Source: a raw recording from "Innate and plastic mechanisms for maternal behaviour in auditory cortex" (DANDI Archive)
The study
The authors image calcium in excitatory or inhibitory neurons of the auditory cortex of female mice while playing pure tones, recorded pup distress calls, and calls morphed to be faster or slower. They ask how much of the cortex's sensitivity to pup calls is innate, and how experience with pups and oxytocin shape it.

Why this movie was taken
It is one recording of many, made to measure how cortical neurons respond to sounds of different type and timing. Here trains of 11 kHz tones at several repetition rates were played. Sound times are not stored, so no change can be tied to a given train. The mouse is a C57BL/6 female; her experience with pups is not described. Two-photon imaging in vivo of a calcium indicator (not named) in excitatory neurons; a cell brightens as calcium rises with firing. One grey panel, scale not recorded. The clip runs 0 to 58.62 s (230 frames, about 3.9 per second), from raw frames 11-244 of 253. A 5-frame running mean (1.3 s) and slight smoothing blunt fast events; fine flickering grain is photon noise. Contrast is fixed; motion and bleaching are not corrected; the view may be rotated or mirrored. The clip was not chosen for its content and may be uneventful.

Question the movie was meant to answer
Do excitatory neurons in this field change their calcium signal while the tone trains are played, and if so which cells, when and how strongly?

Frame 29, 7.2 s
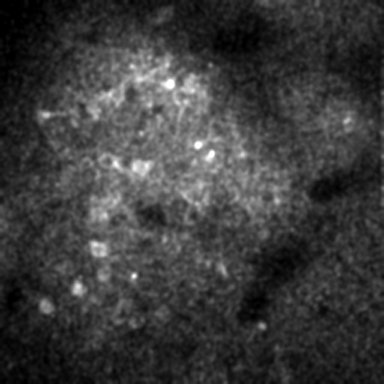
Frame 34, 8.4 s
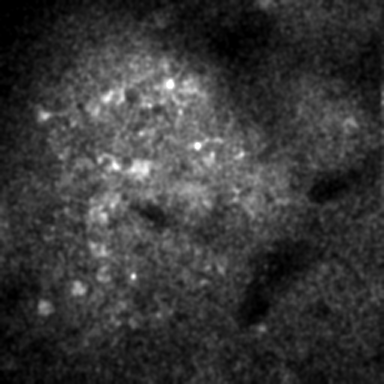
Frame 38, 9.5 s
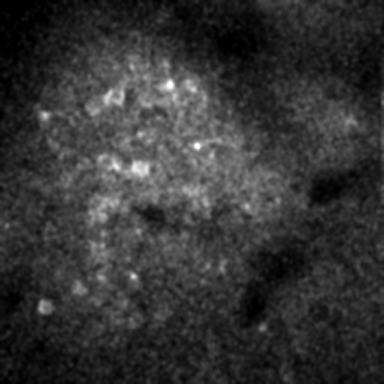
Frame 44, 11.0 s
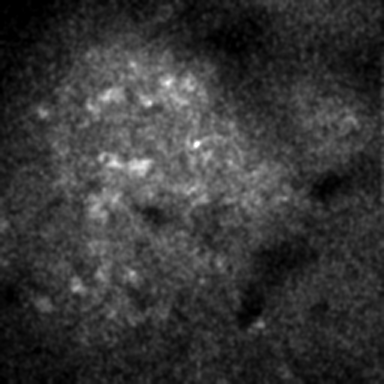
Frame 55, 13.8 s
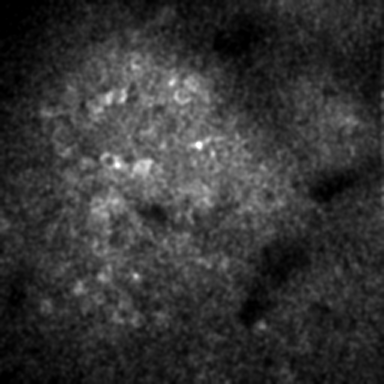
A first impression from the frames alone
Field-wide rises keep a roughly 10.3 s grid and resume on phase after a missing one. The notes give neuropil peaks at 7.4, 17.7 and 27.9 s and a faint rise at 38.4 s. Nothing clear occurs near 48.6 s, and a new rise is climbing at 58.6 s. Extending the early spacing predicts slots near 48.6 and 58.9 s, so the last event comes back on the old grid after an empty slot. Inference: an internal oscillator with a refractory period could drift or reset after a failed cycle, whereas an external clock would hold its phase. Regular tone trains with responses that depend on rate or adapt would give this pattern. Rivals are a stable slow cortical rhythm, regular twitches, or chance with so few events. Sound times are missing and the last peak is not seen.

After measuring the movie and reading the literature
Brain tissue brightens on a ten-second schedule
A patch of mouse hearing cortex brightened as a whole three times about 10.2 seconds apart and then more weakly, most likely because sounds started on a fixed timer, but the sound times were not stored and the claimed return of the rhythm after a missed beat was not clearly shown.

What cannot be tested comes first: there are no sound times, no silent recording, and the last peak lies outside the clip. Sound as the cause is therefore inferred.

The field of excitatory neurons and neuropil brightened together at 7.4, 17.7 and 27.9 s by about 12-16%, then weakly at 38.7 s. Of six slots on the proposed grid, three are strong, one is weak, one is not above fluctuation, and the last starts early and is cut off. Motion explains little, no frames repeat and few pixels saturate, and the rise scales with tissue brightness.

The useful new evidence is absolute timing. Searching for jumps without a grid puts the three largest at raw frames 40, 80 and 120, give or take one or two frames. The best period was 40 frames in all 15 analysis settings, with phase 0 in 11 and 39 in 4, and it survived dropping any one of the three strong slots. Simulated slow fluctuations matched the score in 0-0.8% of runs. Averaging five frames cannot create a ten-second period, and the result holds without undoing it. Train and call recordings in the record are 20 frames more than a multiple of 40, which fits one sound every 10.24 s but also other trial lengths. A rhythm made by the brain has no reason to count from the start of the microscope, so I favour an external clock (about 75%).

The headline claim, a skipped beat and return on phase, is undecided. The 'empty' slot holds a low plateau. The last rise is steepest three frames before the predicted 240, and a dendrite and bright spots were active from about 55 s. After raw 130, phase 0 is the best of 40 at the fixed period, but slots 4 and 5 alone rank 8 of 62.

One of five other movies repeats it: a second mouse hearing 11 kHz trains has best periods of 41 and 40 frames at nearly the same phase, although the stricter test gives p = 0.075. Four of five do not, including this mouse with 32 kHz trains. Off-grid rises occur in every movie, including this one, so an internal rhythm keeps about 18%.

The session name lists 150, 50, 350, 500 and 900. A preference for fast trains could give the declining responses, but with one trial each and a guessed order this is only a lead. The paper could not be opened. Sound-locked calcium responses (PMC6901683) and dependence on sound interval (PMC2679037) are known. The finding is most likely the experiment's own schedule: ordinary.

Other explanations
1. Internal slow rhythm or spontaneous population events: about 18%. For: off-grid rises in the main movie and larger off-grid jumps in others, 4 of 5 movies without the lock, last rise 3 frames early. Against: period of 40 whole frames at zero phase from recording start, and EV62 near the same phase; a brain rhythm should not know when recording began.
2. Arousal, twitch or motion as sole cause: about 4%. Shift correlations are low (0.29, 0.23) and the raw-80 event has a steady field, though the field drifts near raw 120. Body movement was not recorded; sound-evoked movement is not excluded.
3. Pick-up or gain change locked to stimulus hardware: about 2%. The rise is not additive; event maps look uneven but were too noisy to exclude gain firmly.
4. Chance: about 1% on the surrogates, which rest on a simple model and on a finding picked after viewing.

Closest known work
Nearest opened: PMC6901683 (passages read), two-photon imaging in mouse auditory cortex with sound-locked calcium responses averaged over repeats and neuropil treated as a signal that may be tuned. Same kind of signal; it uses tones and does not ask about a clock or missed slots. PMC2679037 (passages read): spikes of single units in awake cat auditory cortex depend on inter-click interval of 2-480 ms; supports rate dependence in general, in another species and signal. PMC8387235 (passages read): related laboratory work with auditory cortex photometry and pup calls; different tone timing. PMC7677212 (source, could not be opened). PMC10499203 (abstract only): sound and locomotion jointly shape auditory cortical activity. Left as new: only this recording's timing relative to its own start, a property of the protocol if the explanation is right.

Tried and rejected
Simple window contrast with the averaging left in: phase 0 ranks 2 of 40 in the main movie, 4 in EV62, 8 in NV66 32 kHz, 11 in NV140, 15 in NV50; NV66 pure tones 11 of 20. Pure tones have a spectral peak at 20.0 frames but fail the phase test (p = 0.40). Blocks: 85 of 1382 lock at phase 0 in the main movie, best of 40 phases (median 6.5); with the field mean removed 23 blocks, rank 3; no other movie has phase 0 as its best 40-frame phase, so the lock is mostly whole-field and not shown for single cells. Event maps correlate only 0.05-0.22 between grid events, too noisy to show one recurring pattern. Could processing make it? The 5-frame mean (1.3 s) cannot create a 10-s period but moves onsets by up to 2 frames; undoing it might favour multiples of 5, yet surrogates show no steady preference for them and the result holds without it. The excerpt hides raw 1-10 and the last peak.

